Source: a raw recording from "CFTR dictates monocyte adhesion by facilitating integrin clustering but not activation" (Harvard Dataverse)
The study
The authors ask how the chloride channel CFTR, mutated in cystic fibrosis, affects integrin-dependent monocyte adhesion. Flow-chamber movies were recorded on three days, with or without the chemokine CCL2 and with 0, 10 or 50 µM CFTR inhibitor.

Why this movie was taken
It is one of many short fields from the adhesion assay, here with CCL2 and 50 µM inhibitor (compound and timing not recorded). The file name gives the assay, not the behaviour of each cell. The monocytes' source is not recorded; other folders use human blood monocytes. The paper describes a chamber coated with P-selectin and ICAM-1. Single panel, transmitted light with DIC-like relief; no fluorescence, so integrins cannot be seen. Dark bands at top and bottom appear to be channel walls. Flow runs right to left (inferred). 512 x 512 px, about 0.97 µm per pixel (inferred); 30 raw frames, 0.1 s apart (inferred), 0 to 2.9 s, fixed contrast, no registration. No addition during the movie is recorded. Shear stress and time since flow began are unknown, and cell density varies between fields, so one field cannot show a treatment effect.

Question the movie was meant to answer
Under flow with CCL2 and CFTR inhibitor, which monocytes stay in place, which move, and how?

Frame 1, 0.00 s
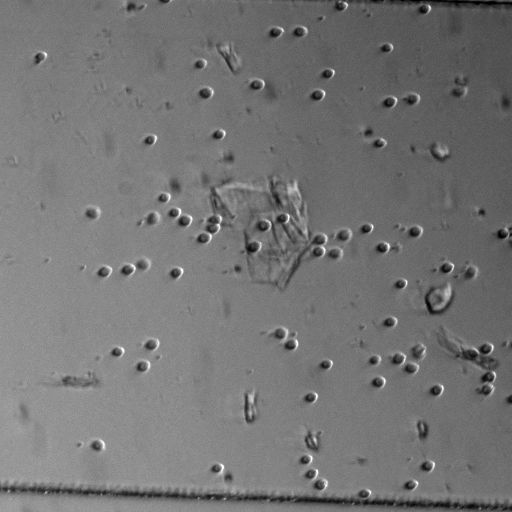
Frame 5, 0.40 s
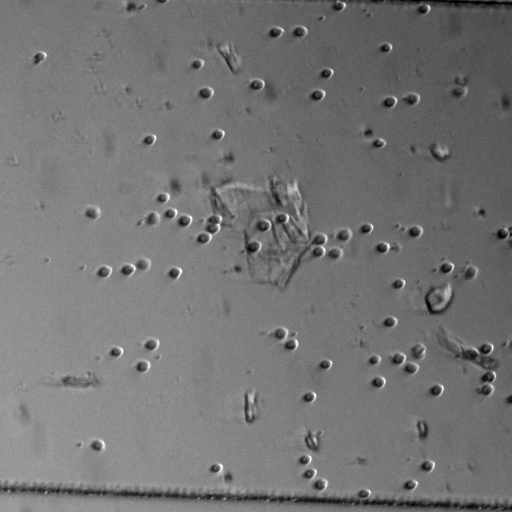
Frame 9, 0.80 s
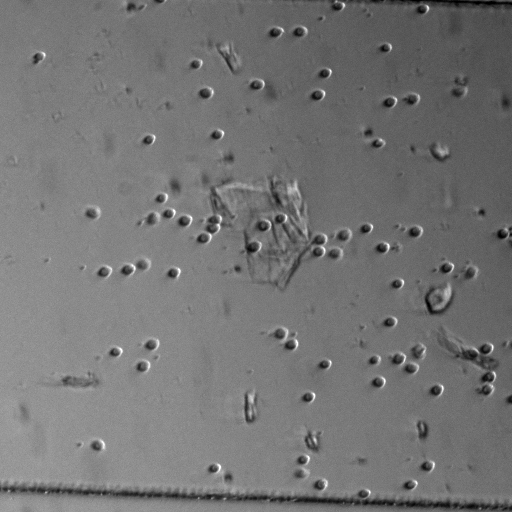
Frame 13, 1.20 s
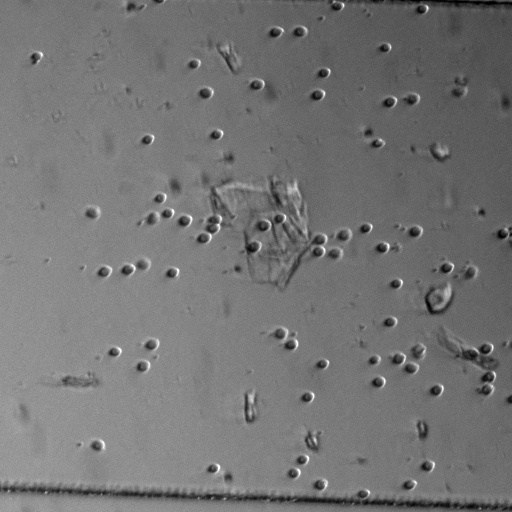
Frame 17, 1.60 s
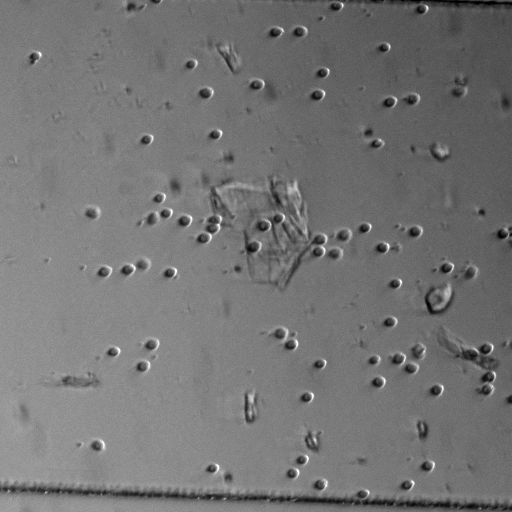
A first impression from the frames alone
A platelet-sized body creeps downstream at roller-like speed between two monocytes that hold still. Seen: a small body, much smaller than a monocyte, starts at the upstream side of the gap between two holders and ends between them. By eye it moves roughly 10-12 µm in 2.9 s. It barely moves in the first second and covers most of the distance after about 1.2 s. Other small specks, one above the upright fragment and one beside the neighbouring stationary pair, do not move, so this is not drift. The notes do not mention it. Known: PSGL-1 on monocyte-derived vesicles and P-selectin ligands on platelets can engage P-selectin, and a free particle at the floor would normally be carried much faster. Inference: it may be a platelet, microvesicle or cell fragment translocating on short-lived bonds, or a body pulled or released by one of the holders. If so, the coated floor supports rolling by objects with no CCR2-driven arrest programme, and some of the creeping may need no monocyte signalling. Its speeding up could reflect bond loss or faster flow in the gap.

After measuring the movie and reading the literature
A tiny speck creeps downstream among stationary monocytes
In one movie, one speck much smaller than a monocyte slides about 13 micrometres downstream in 3 seconds, speeding up as it passes between two cells that do not move; of 416 specks followed in six movies only 3 moved clearly, and what the speck is or what holds it is unknown.

What the speck is, and whether P-selectin holds it, could not be tested: there is no label, blockade, uncoated control, focus series or free-particle speed. What follows is about motion.

One body, much smaller than a monocyte, moves 12.8 µm downstream in 2.9 s between two cells that move less than 0.05 px. All frames are raw and unaveraged. Drift is at most 0.2 px, frame differences are flat, and injected copies of the speck are tracked at their known speeds. Projection, averaging or excerpting therefore did not make the motion. The 2.9 s clip does cut it off: earlier and later behaviour are unseen, and both scale and frame rate are inferred.

It nearly rests for 0.4 s, creeps at 2-3 µm/s like the field's monocytes, then runs at 8 µm/s from about 2 s. That is later than the first reader thought. The late speed exceeds all 22 tracked movers in this field, but monocytes in two other fields exceed it (1 of 13 and 1 of 21), so it is not unusual for the assay. The field's movers as a group do not speed up.

Such motion is rare. Of 416 small bodies in six movies, 3 moved at least 2 px downstream, none upstream, and only this one more than 5 px. The two others crept 2-4 px; one was 37 px from the nearest cell and without CCL2. So neighbouring cells or CCL2 are not required for weak creeping, on one example. All three are in inhibitor-treated fields (3/231 against 0/185), too few to compare. Seven tracks were left out for jumps, some upstream; by eye the tracker had switched to neighbouring cells or blur. One further body moved sideways beside a moving cell, probably contamination.

The preferred reading, about 65%, is a small body loosely held on the floor and dragged by flow as its hold weakens. P-selectin bonding is only one version, about 20%. A body trailing rigidly behind the roller 41 µm downstream is rejected: such a link would give a step correlation near 0.83, and 0.30 was found. An elastic link is still possible. So is a pull from the upper holder, toward which it veers 2.8 px, although streamlines in the gap could do the same. Free specks moving fast would be invisible to my detector, so 'slower than free' remains inference.

The record does not mention such bodies and the source paper could not be opened. The nearest work I opened describes platelet rolling in vessels, with P-selectin among its mediators. What remains is a minor, unidentified case, useful mainly as a caution for automated tracking.

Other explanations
1. Tether end or fragment trailing the downstream roller (about 10%). For: nearly on its upstream line; separation stays 41.5-43 px for 2 s. Against: step correlation 0.30 at best, inside the 0.01-0.62 range of all movers; a simulated rigid link with tracking jitter would give median 0.83, above 0.62 in 99% of runs. Separation then shrinks to 38 px, and about 41 µm exceeds the 30.1 µm maximum tether in PMC4928115. An elastic link is not excluded; the search for a visible line was spoilt by cell halos.
2. Pulled by a thin process of a holder (about 12%). For: approaches both holders, veers to the upper one, accelerates. Against: no visible link, holders move <0.05 px, no docking; the isolated example had no cell within 37 px. Not testable without a membrane label.
3. Free or height-changing particle in slow near-wall flow (about 10%). For: near-wall flow is uncalibrated. Against: more than threefold acceleration with no field-wide change; appears in focus with fixed specks.
4. Flow diverted or quickened in the gap: may explain the veer and late speed-up here; not tested, and the isolated example shows it is not needed for creeping.
5. Drift, noise, tracker error: excluded. 6. Field-wide surge: excluded.

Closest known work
Nearest: PMC3665258 (opened at passages). Platelets roll on inflamed arteriolar endothelium; it states that P-selectin with PSGL-1 or GPIb, and VWF, mediate the interaction. Same: small blood body moving slowly on an adhesive surface. Differs: labelled platelets, in vivo, 'rolling' means <5% of maximum velocity. What is left as new here: only that unidentified small bodies occasionally creep in this particular monocyte assay (3 of 416).
PMC8230032 (opened at passages): broken tethers of rolling neutrophils leave elongated fragments. Same: possible leukocyte fragment on the floor. Differs: elongated, neutrophil, no creeping in the passages read.
PMC4928115 (opened at passages): neutrophil tethers on P-selectin, mean 9.8, maximum 30.1 µm. Differs: high shear; here the roller is about 41 µm away.
PMC6722823 (opened at passages): sulfatide liposomes bind P-selectin; not rolling, and platelet flow was over collagen or fibrinogen.
Recalled only, not found or opened: reports of platelets rolling on P-selectin and of ligand-coated beads rolling without a cell.

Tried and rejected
Drift, noise and tracker error: rejected. Flow surge: rejected. Rigid coupling to the roller: rejected; elastic coupling untested. Visible tether: uninformative. Free-flow calibration: blind to fast specks. Apparent upstream tracks: by eye, tracker switches to cells. Treatment comparison: too few events. Ten searches; several selectin-particle queries returned only leukocyte papers.

